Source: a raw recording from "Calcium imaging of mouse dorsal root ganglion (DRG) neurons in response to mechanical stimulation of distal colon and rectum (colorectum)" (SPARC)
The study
The authors remove the mouse colorectum with its spinal nerves and T12 to S1 DRGs, keep them in 32–34°C Krebs solution, and stimulate the colorectum mechanically (distension, mucosal shear) and then chemically, to characterise the chemosensitivity of colorectal afferents and locate them across ganglia.

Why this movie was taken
It is one of many recordings in a systematic survey, not chosen for what it shows. It films the L5 DRG of mouse 20200910 (saline group), live and still connected to the colorectum. VGLUT2 sensory neurons express GCaMP6f (brighter when calcium rises); only a small share of a ganglion's neurons serve the colon. The stimulus, read from the file name, is graded distension (steps from 15 to 60 mmHg); onset times are not recorded. Left: widefield fluorescence, reduced in size. Right: same field, aligned, each spot's rise over baseline relative to its surroundings (black none, white 6%), lightly smoothed; whole-field changes are hidden, and movement, focus shifts or debris can light it up. 106 frames, one kept in 2 of 211, no time stamps (complete recordings last about 30 to 35 s); brief events can be missed. Scale unknown.

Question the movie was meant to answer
Do any neurons in this ganglion change their calcium signal during colorectal distension, and if so which, when and for how long?

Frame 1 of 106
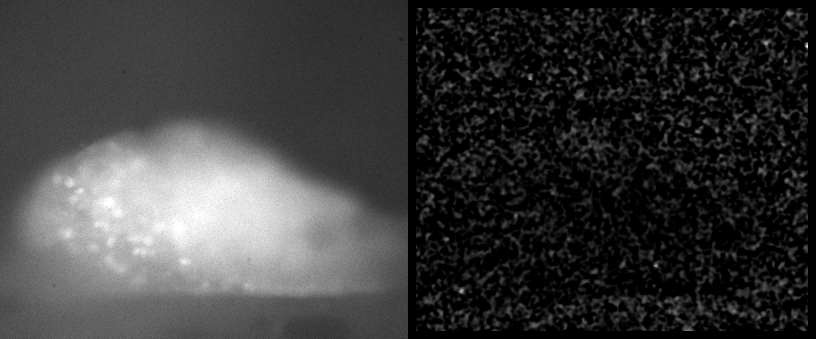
The L5 ganglion holds the cell bodies of sensory neurons whose axons split, one branch running to the periphery and the other to the spinal cord. A few of these neurons may serve the colorectum, while most L5 neurons are known to supply the hindlimb and other somatic tissue. When the colon wall stretches, mechanically gated channels depolarise the afferent endings. If they reach threshold, spikes travel up the nerve and invade the soma, where voltage-gated calcium channels open and GCaMP6f brightens. In other preparations its signal rises within about a tenth of a second of a spike burst and decays over several tenths, so the soma reports the firing of a distant ending. Graded distension asks which neurons are recruited, and whether they have low or high thresholds and adapt or keep firing.

For now the ganglion looks quiet. Dozens of somata stand out at its blunt end, but their steady glow probably reflects indicator level, resting calcium and focal depth, not firing. The rest glows diffusely, probably from out-of-focus cells and axons, so responders there would be harder to resolve. The change map shows only speckle, with no soma-shaped rise among the visible neurons, as expected if colonic afferents are silent before stretch.

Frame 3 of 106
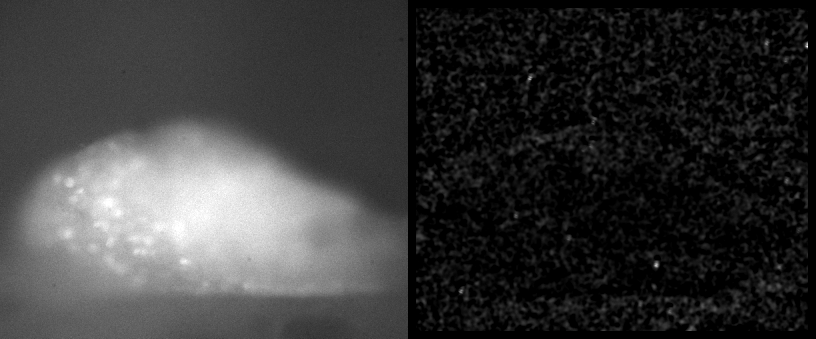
The L5 neurons remain quiet: no soma among the resolved cells at the blunt end brightens above its own baseline, and the pattern of brighter and dimmer cell bodies is unchanged. The brightest point on the change map, near the ganglion's lower margin, is probably not a neuron. It lies beside a small dark speck in the raw image, as do similar points outside the tissue, so slight movement relative to fixed debris explains it better than calcium entry. The faint band along the upper edge also follows the tissue border rather than any cell body, which suggests a small shift or focus change.

Without a stimulus time, this silence could mean that stretch has not begun or that the pressure is still below the threshold of any colonic afferents in view. It also shows little sign of strong ongoing firing in the resolved neurons, though single spikes or deep cells could be missed.

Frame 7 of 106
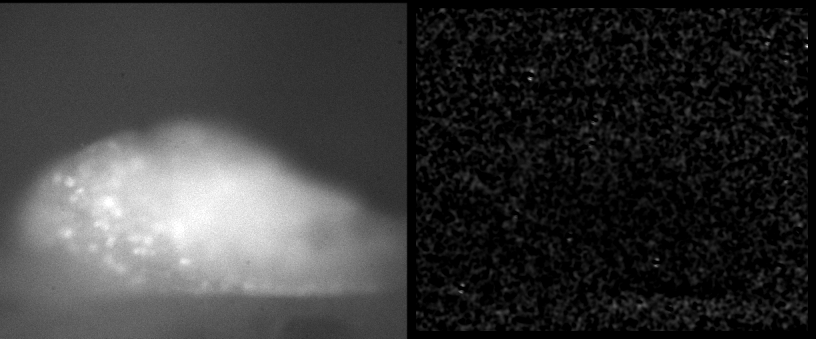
No L5 neuron has yet responded: the somata at the blunt end keep their relative brightness, and none shows a cell-sized rise that builds or outlasts the speckle. What changes is the ganglion's position. After lying still it shifts sideways within two or three images, by about a quarter of a soma's width, towards its domed edge. The bright points at the dark specks, within the ganglion's outline and out in the bath, split into pairs in the same direction, as expected of tissue sliding past specks fixed in the light path, so these are not cells. The band along the upper edge fades too, which fits the shift or a focus change rather than calcium entry.

A quick step from rest fits a pull through the attached nerve as the colon fills better than slow drift, although bath flow could do the same, so one step cannot yet date the stretch. Any colonic afferents among the resolved cells are still silent or firing too sparsely to detect.

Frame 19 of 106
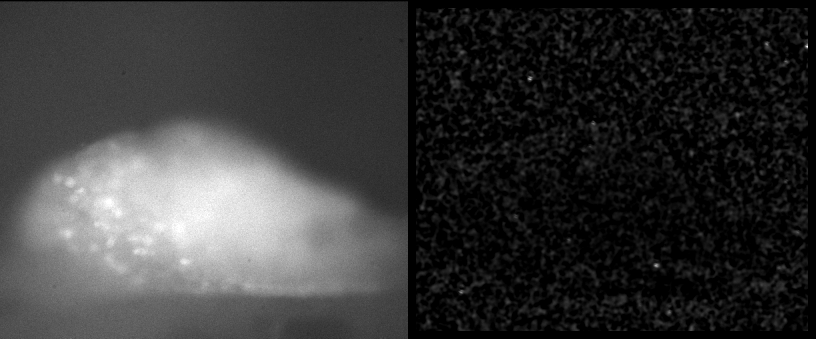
The resolved L5 neurons stay silent: the somata at the blunt end keep their brightness relative to one another, and no cell-sized rise appears and persists. If this is a complete recording, the interval spans roughly 3 to 4 s at about three images per second. A sustained train of spikes in any of these cells should therefore have shown as a rise lasting several frames, although an isolated spike could slip through.

The ganglion, meanwhile, stays displaced, creeping a little further to about a third of a soma's width, then returns most of the way to its starting position in a single image at the end. The points at the fixed specks stay paired through the hold and become single together, in the bath as well as over the tissue. Counting its onset in the previous interval, the displacement lasted about 4 s. Earlier work with this kind of preparation held each pressure for 5 s (PMC6513768), so a first distension step that tugs on the nerve and is then released is a reasonable guess, but bath flow is not excluded.

If that was the lowest pressure, no low-threshold stretch-sensitive afferent is detectable among these neurons.

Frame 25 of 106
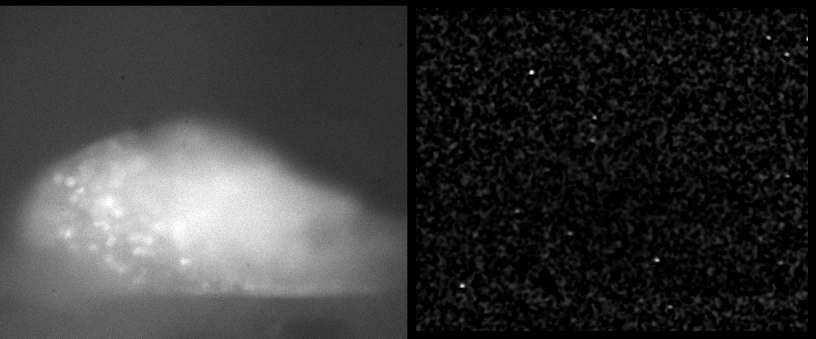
The L5 neurons still show no response, but the ganglion makes its clearest movement so far. It rests near its starting position for the first images, then steps out again the same way as before and farther, to nearly half a soma's width, in under a second if the assumed timing holds. The bright points at the fixed specks dim together, then return more strongly on the other side of the specks, in the bath as well as over the tissue. Slow drift fits this poorly. A second, larger tug in the same direction fits a stronger pull through the nerve, as a higher pressure step would give, better than random bath flow, though no pressure is recorded.

The resolved somata at the blunt end keep their relative brightness, and none gains a cell-sized rise during or just after the shift. If stretch did cause the movement, it has not yet driven detectable firing in these cells, which could serve other tissue or need higher pressure.

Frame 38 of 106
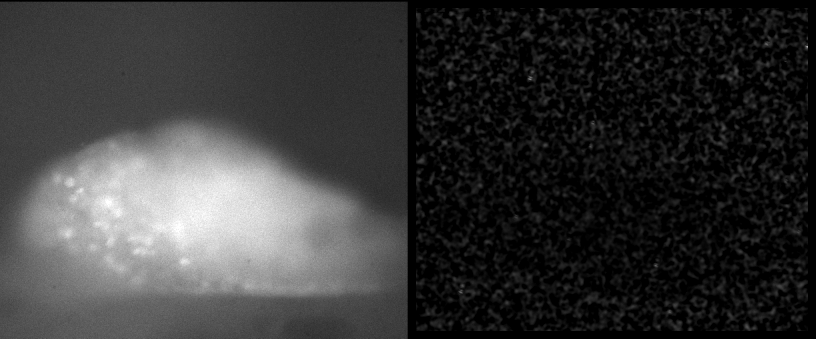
The ganglion holds its displaced position, steady to within a small fraction of a soma's width, then goes back most of the way to its starting position in one quick step, while its resolved neurons stay silent. The bright points at the fixed specks persist together, in the bath and over the tissue, then nearly vanish together at the end, as the specks change position relative to the somata. Counted from its onset, this second hold lasts about 4 to 5 s if the assumed timing holds, as long as the first but larger. A hold and release that repeats with the same duration and a greater size is what a stepped load on the attached nerve would give, so these are probably the first two pressure steps; bath flow or the mount would have to mimic that pattern.

No soma at the blunt end gains a cell-sized rise during the hold or the return. The pull on the nerve therefore did not evoke detectable sustained firing in these cells, and no resolved neuron yet behaves like a distension-sensitive afferent. Weak responses in the diffuse, deeper part would be missed.

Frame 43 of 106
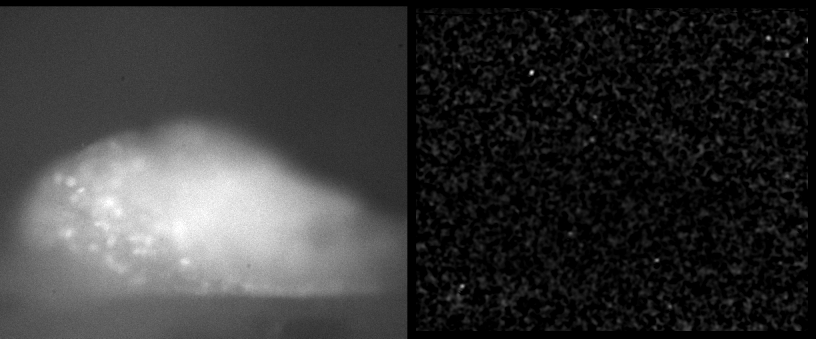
The ganglion rests near its starting position for about a second, then steps out a third time within one image, to about half a soma's width, while its resolved neurons remain silent. The points at the fixed specks keep to one side during the rest, then reappear displaced to the other, over the tissue and in the bath. The step goes the same way as the previous two and slightly farther, and its onset follows the second by nearly the same interval as the second followed the first, about 6 s if the assumed timing holds.

Evenly spaced steps of growing size fit a programmed series of pressures pulling on the nerve far better than bath flow, vibration or irregular colon contractions. They probably date the distension, although no pressure trace confirms it.

The somata at the blunt end keep their relative brightness, and none shows a cell-sized rise at either position. If the third pressure has just been reached, no detectable afferent among them has yet been recruited.

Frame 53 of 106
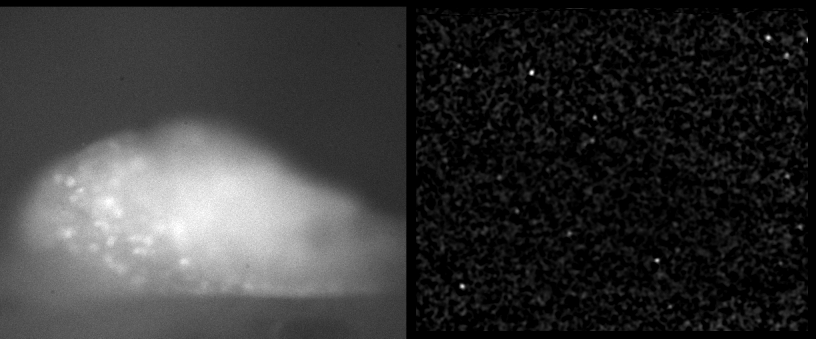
The resolved L5 neurons remain silent while the ganglion holds its third displaced position, steady at about half a soma's width. The points at the fixed specks strengthen together over the first image or two, then stay on the same side of the specks, in the bath and over the tissue, for the rest of the interval. That is about 3 s if the assumed timing holds. A flat hold after a quick step, larger than the two before it, supports steady traction through the nerve from a third pressure step rather than relaxation of the mount or fluctuating bath flow.

No soma at the blunt end gains a cell-sized rise during the hold. Half the recording has passed without a detectable sustained response. If these are the lower distension pressures, the resolved cells probably supply other tissue or have thresholds not yet reached; sparse spikes and deep cells could still be missed.

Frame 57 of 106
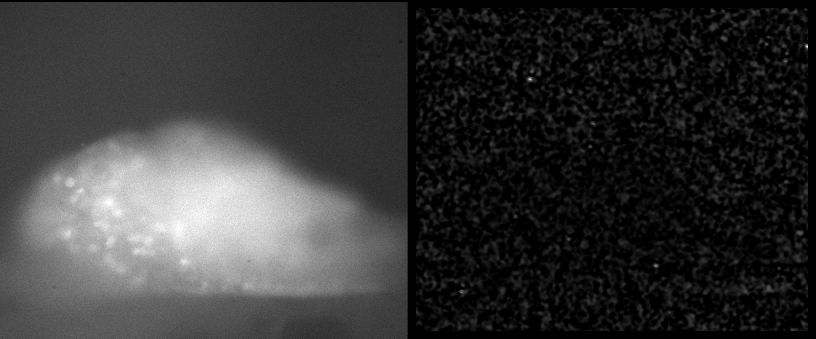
The ganglion keeps its displacement for the first image or two, then returns most of the way to its starting position in under a second if the assumed timing holds, while its resolved neurons stay silent. The points at the fixed specks shrink and split together, then return weakly on the other side, in the bath and over the tissue. This ends a third hold of about 4 s, as long as the first two, and the return is again quick. Release of a pull through the nerve, as when a pressure step ends, fits this regularity best; relaxation of the mount or a chance disturbance of the bath fits poorly.

The faint band that appears along the ganglion's lower margin follows the tissue border, so it probably reflects this shift rather than calcium entry. No soma at the blunt end gains a cell-sized rise before, during or after the return, so neither the movement nor the stretch probably behind it has recruited a detectable afferent among these cells.

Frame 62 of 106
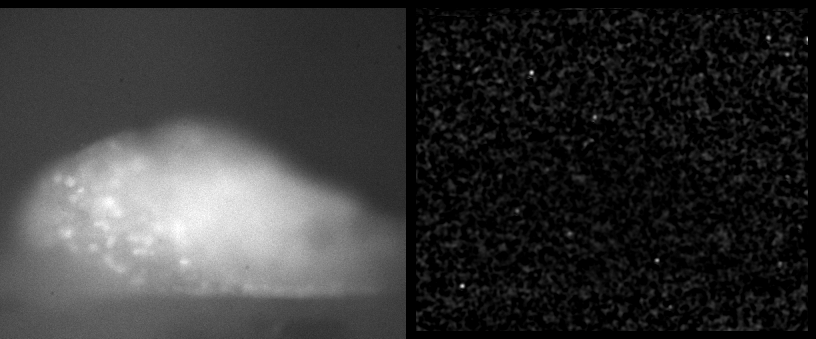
The ganglion rests near its starting position for about a second, then steps out a fourth time, farther than before, to nearly two-thirds of a soma's width, in under a second if the assumed timing holds. Its resolved neurons are still silent as it arrives. The points at the fixed specks hold, weaken together, split, then reappear strongly on the other side, in the bath as well as over the tissue. The band along the lower margin fades over the same interval, which supports reading it as an effect of position and not of calcium entry.

Four steps in one direction, evenly spaced and each larger than the last, match a graded series of 15, 30, 45 and 60 mmHg in number and order, so the colon has probably just reached its highest pressure. The movement is only an indirect marker, because no pressure was recorded.

No soma at the blunt end gains a cell-sized rise before or just after the step. Faint patches towards the tapered end barely exceed the speckle and match no resolved cell, so no distension-sensitive afferent can yet be claimed.

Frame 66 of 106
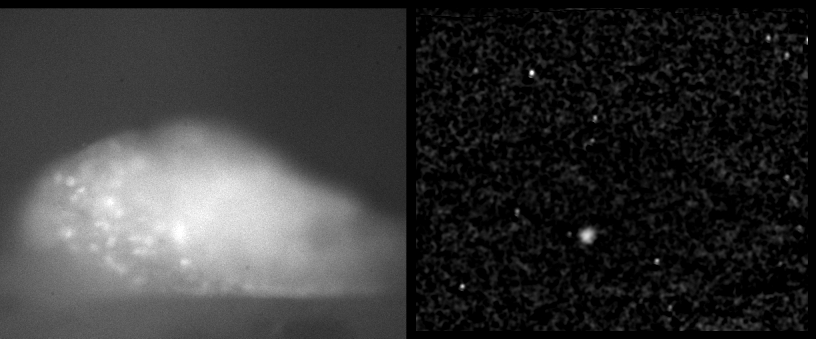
One L5 neuron has probably begun to fire, the first convincing response in this recording. Its soma, already bright at rest, lies where the resolved cells at the blunt end meet the diffuse tissue. It shows a faint rise in the first image of the interval, a clear one in the next, and then strengthens to a rise of about 4% over its surroundings, probably an underestimate against so much out-of-focus light. GCaMP6f brightening over about a second, if the assumed timing holds, fits calcium accumulating from a train of spikes better than a single spike.

Movement explains this poorly. The patch is cell-sized and compact, and it grows while the points at the fixed specks stay nearly steady on one side, so the ganglion is holding its position.

The rise starts within about half a second of the ganglion's fourth and largest displacement, probably the highest pressure step, and this soma did nothing at the three smaller ones. That fits a high-threshold afferent. In earlier recordings of this kind only 7 of 791 colorectal afferents lay in L5, and all seven were high-threshold muscular units (PMC6513768). Direct excitation by the tug on the nerve or a coincidental spontaneous burst remains possible. The neighbouring somata remain silent.

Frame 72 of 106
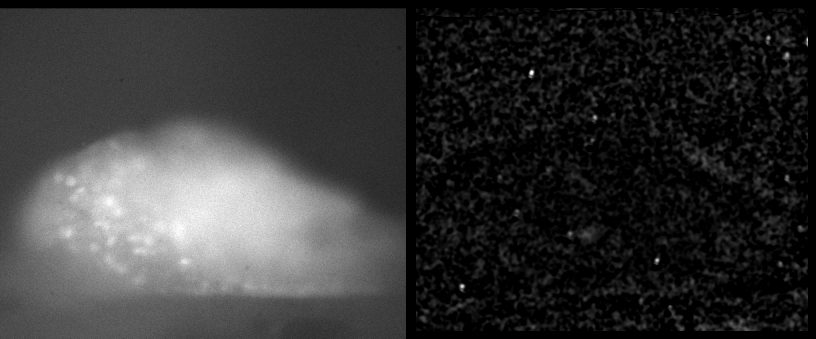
The responding L5 neuron has probably slowed to a few spikes or stopped, and its calcium is being cleared by pumps and intracellular stores. Its soma stays close to its peak for one more image, then dims to a faint trace, about a quarter of the peak, over about 1.5 s if the assumed timing holds. From first rise to this point the response lasts roughly 3 s. A decline without a second strong rise fits one short burst followed by slow clearance from the soma, or firing that tapers off.

The points at the fixed specks stay on the same side throughout and the ganglion remains at its largest displacement, so sideways movement does not explain the fading. A faint band grows along the ganglion's sloping upper edge, but it follows the border and probably reflects a slight tilt or focus change.

If that displacement marks pressure still being held, the neuron is adapting under constant stretch rather than following the pressure. A spontaneous burst, or one caused by the onset of the tug, would fade the same way. No neighbouring soma has joined it.

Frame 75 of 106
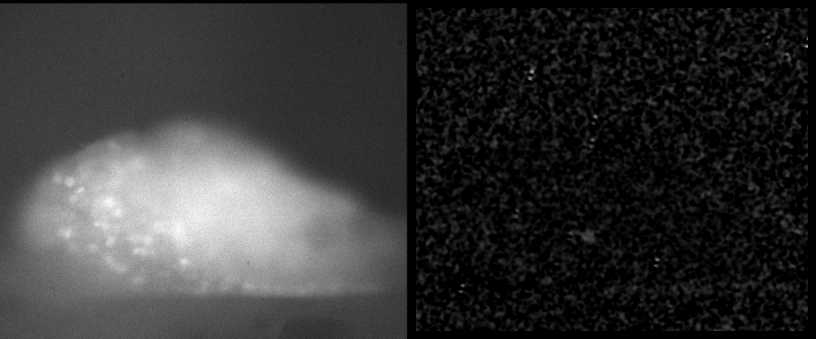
The responding L5 neuron has not fully returned to rest. Its soma keeps a faint calcium elevation, about a third of the peak, with no clear further fall and no second strong rise, for about a second if the assumed timing holds. The response has therefore lasted nearer 4 s than the 3 s I gave, and the decline now has a weak tail. GCaMP6f alone should decay faster than this, so the cell probably still fires a few spikes or clears calcium slowly, perhaps as mitochondria release what they took up during the burst.

The tail also strengthens the case for a real response. The ganglion holds its largest displacement for most of the interval, then goes back most of the way to its starting position in one image, where the points at the fixed specks shrink and split and the upper-edge band fades, yet the cell-sized patch remains.

This quick return, about 4 s after the step, probably marks release of the highest pressure. The burst then had largely faded while stretch was still held, with at most sparse firing afterwards, which fits partial adaptation. No neighbouring soma has joined it.

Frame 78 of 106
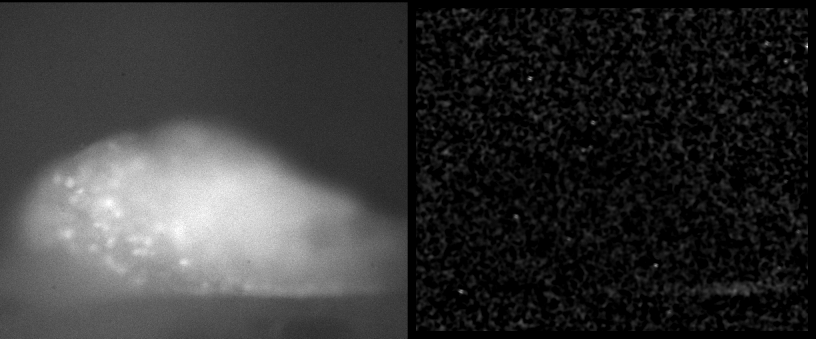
The responding L5 neuron has nearly returned to rest. Its soma keeps a faint trace for one more image, then becomes hard to tell from the speckle. The weak tail is therefore fading, 4 to 5 s after the first rise if the assumed timing holds. With spiking now stopped or very sparse, pumps and intracellular stores can clear the remaining calcium.

The tail fades within about a second of the ganglion's return towards its starting position. That timing fits a few last spikes ending when the probable pressure step was released, but slow calcium clearance would look alike. The ending is also less clean than the onset, because the ganglion is still easing back. The paired points at the fixed specks become single points on one side, in the bath as well as over the tissue, and a band grows along the lower margin, as it did after the third hold. A slight focus change could thus have hidden the last of the tail.

An early burst that fades under maintained stretch fits an adapting, high-threshold afferent; a brief excitation by the tug or spontaneous firing remains possible. No neighbouring soma responds.

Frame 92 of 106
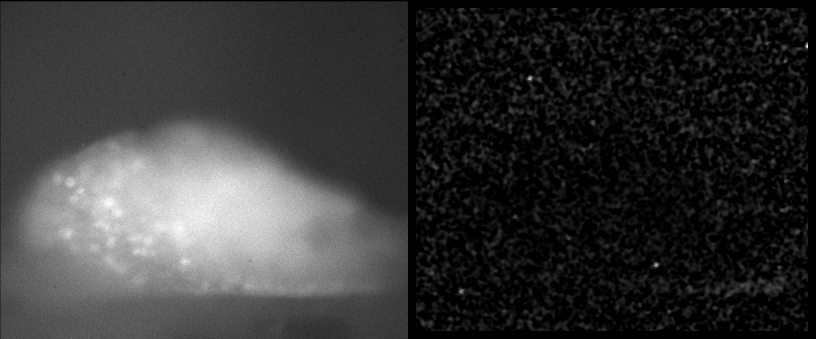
The L5 neuron that responded settles to rest in the first images and stays there, so its calcium rise remains a single transient. Its soma does not rise again above the speckle for about 4 s, if the assumed timing holds. The ganglion also moves little now: it stays close to its starting position, easing back only slightly, the points at the fixed specks keep to the same side, and the faint band along the lower margin persists. A renewed spike train like the first should therefore have been visible, although sparse spikes could be missed.

No further displacement follows at the spacing of the earlier ones, as expected if the pressure series has ended after its fourth step. The neuron's silence now probably means that stretch is off, so it says nothing new about adaptation; that evidence comes from the fading during the last hold. The cell also shows no afterdischarge, which some sensitised afferents could produce once a stimulus ends.

No neighbouring soma at the blunt end is recruited, so the detectable response is still confined to one cell.

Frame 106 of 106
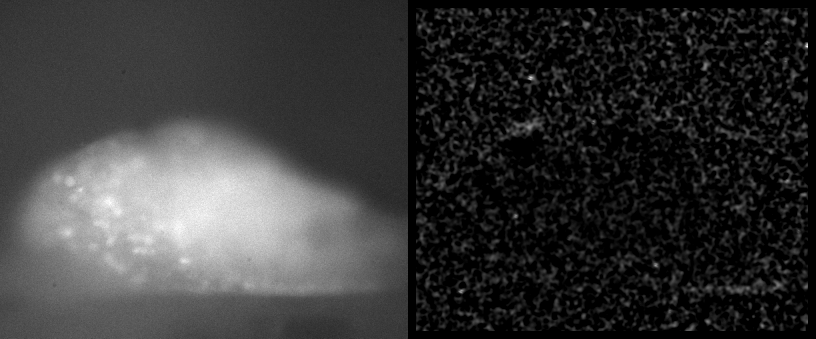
The L5 neuron that fired earlier stays at rest to the end, and no other resolved soma joins it. The new bright patch on the ganglion's upper border, which grows over the last five images or so, is probably not a neuron. It is wider than a cell, lies along the tissue edge above a matching dark patch, and changes shape between images. The ganglion as a whole hardly moves as it appears, so it is local. A fold or lift of the capsule, or loose material drifting past, fits better, although a deep, blurred cell cannot be excluded.

One neuron among dozens therefore gave a single calcium transient of 4 to 5 s, roughly two-thirds of the way through, if the assumed timing holds. It began just after the fourth and largest of four evenly spaced displacements of the ganglion and had mostly faded before that displacement ended. If these mark the pressure steps, the cell behaves like a high-threshold, adapting colonic afferent; without a pressure trace or a repeat, excitation by the tug on the nerve or spontaneous firing remains possible. The silent cells fit L5's mainly somatic supply, though weak or deep responses could be missed.

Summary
Stretch of the colorectum opens mechanically gated channels in afferent endings. Spikes that reach the soma open voltage-gated calcium channels, and GCaMP6f brightens. In this L5 ganglion the dozens of resolved somata at the blunt end stayed silent through frames 1–62, roughly the first 20 s if the recording lasted 30–35 s. The ganglion meanwhile stepped sideways and back, seen against fixed specks over tissue and bath. Four displacements (frames 5–18, 24–37, 43–55 and 61–74) began about 19 frames apart, each lasting about 4 s and each larger than the last, from about a third to two-thirds of a soma's width. They match four graded pressures in number and order, so they probably mark the distension steps, transmitted through the nerve.

From frame 63, just after the fourth step, one soma where the resolved cells meet the diffuse tissue brightened over about a second, then faded to a weak tail while the ganglion was still displaced, and was at rest by about frame 81. That rise of 4 to 5 s fits a burst of spikes followed by sparse firing or slow clearance. No neighbour joined it, and it did not fire detectably again. The late patch on the upper border (frames 102–106) is probably not a neuron.

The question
The answer is probably yes, for one neuron. The soma at the junction of the resolved cells and the diffuse tissue rises in frames 63–66, declines in 67–72, keeps a tail to about 76 and is back at rest by about 81. At the three smaller displacements, and in the rests between them, its signal stayed flat. The rise and most of the decline came while the ganglion held one position, so movement does not explain them.

If the displacements mark 15, 30, 45 and 60 mmHg, the neuron responded only to 60 mmHg, as a high-threshold afferent would. Earlier recordings in this kind of preparation found only 7 of 791 colorectal afferents in L5, all high-threshold muscular units (PMC6513768). Pressure was not recorded and the response occurred once, so cause is not proven. The other resolved neurons gave no detectable sustained response. Sparse spikes and weak or deep responses could be missed.

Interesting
1. The lone neuron faded to about a quarter of its peak while the ganglion was still at its largest displacement. It could be adapting to steady stretch, or have fired one burst at the onset of the pull. I am confident of the transient and moderately confident of its link to the fourth step. Repeated distensions with logged pressure, longer holds at 60 mmHg, no-stimulus controls and colonic retrograde tracing would test this.

2. The ganglion moved in four steps of growing size. A second recording of the same ganglion, at another focal plane, shows the same steps at the same frames, which argues against bath flow or spontaneous colon contractions. A shear recording of another mouse's L5 and a probable distension recording of another mouse's L1 show no such series, so the pull probably depends on the stimulus and on how the nerve lies. It offers a pressure marker, but also a confound: the largest tug might excite the axon or soma directly. Anchoring the nerve during distension, and displacing the ganglion without distension, would separate the two.

3. Resting brightness varied widely among silent somata, and the responder was among the brighter ones. Brightness could reflect indicator level, resting calcium or depth; I am confident of the variation but not its source. Confocal imaging with a calcium-independent reference, then high potassium, would separate these and show which silent cells can respond.

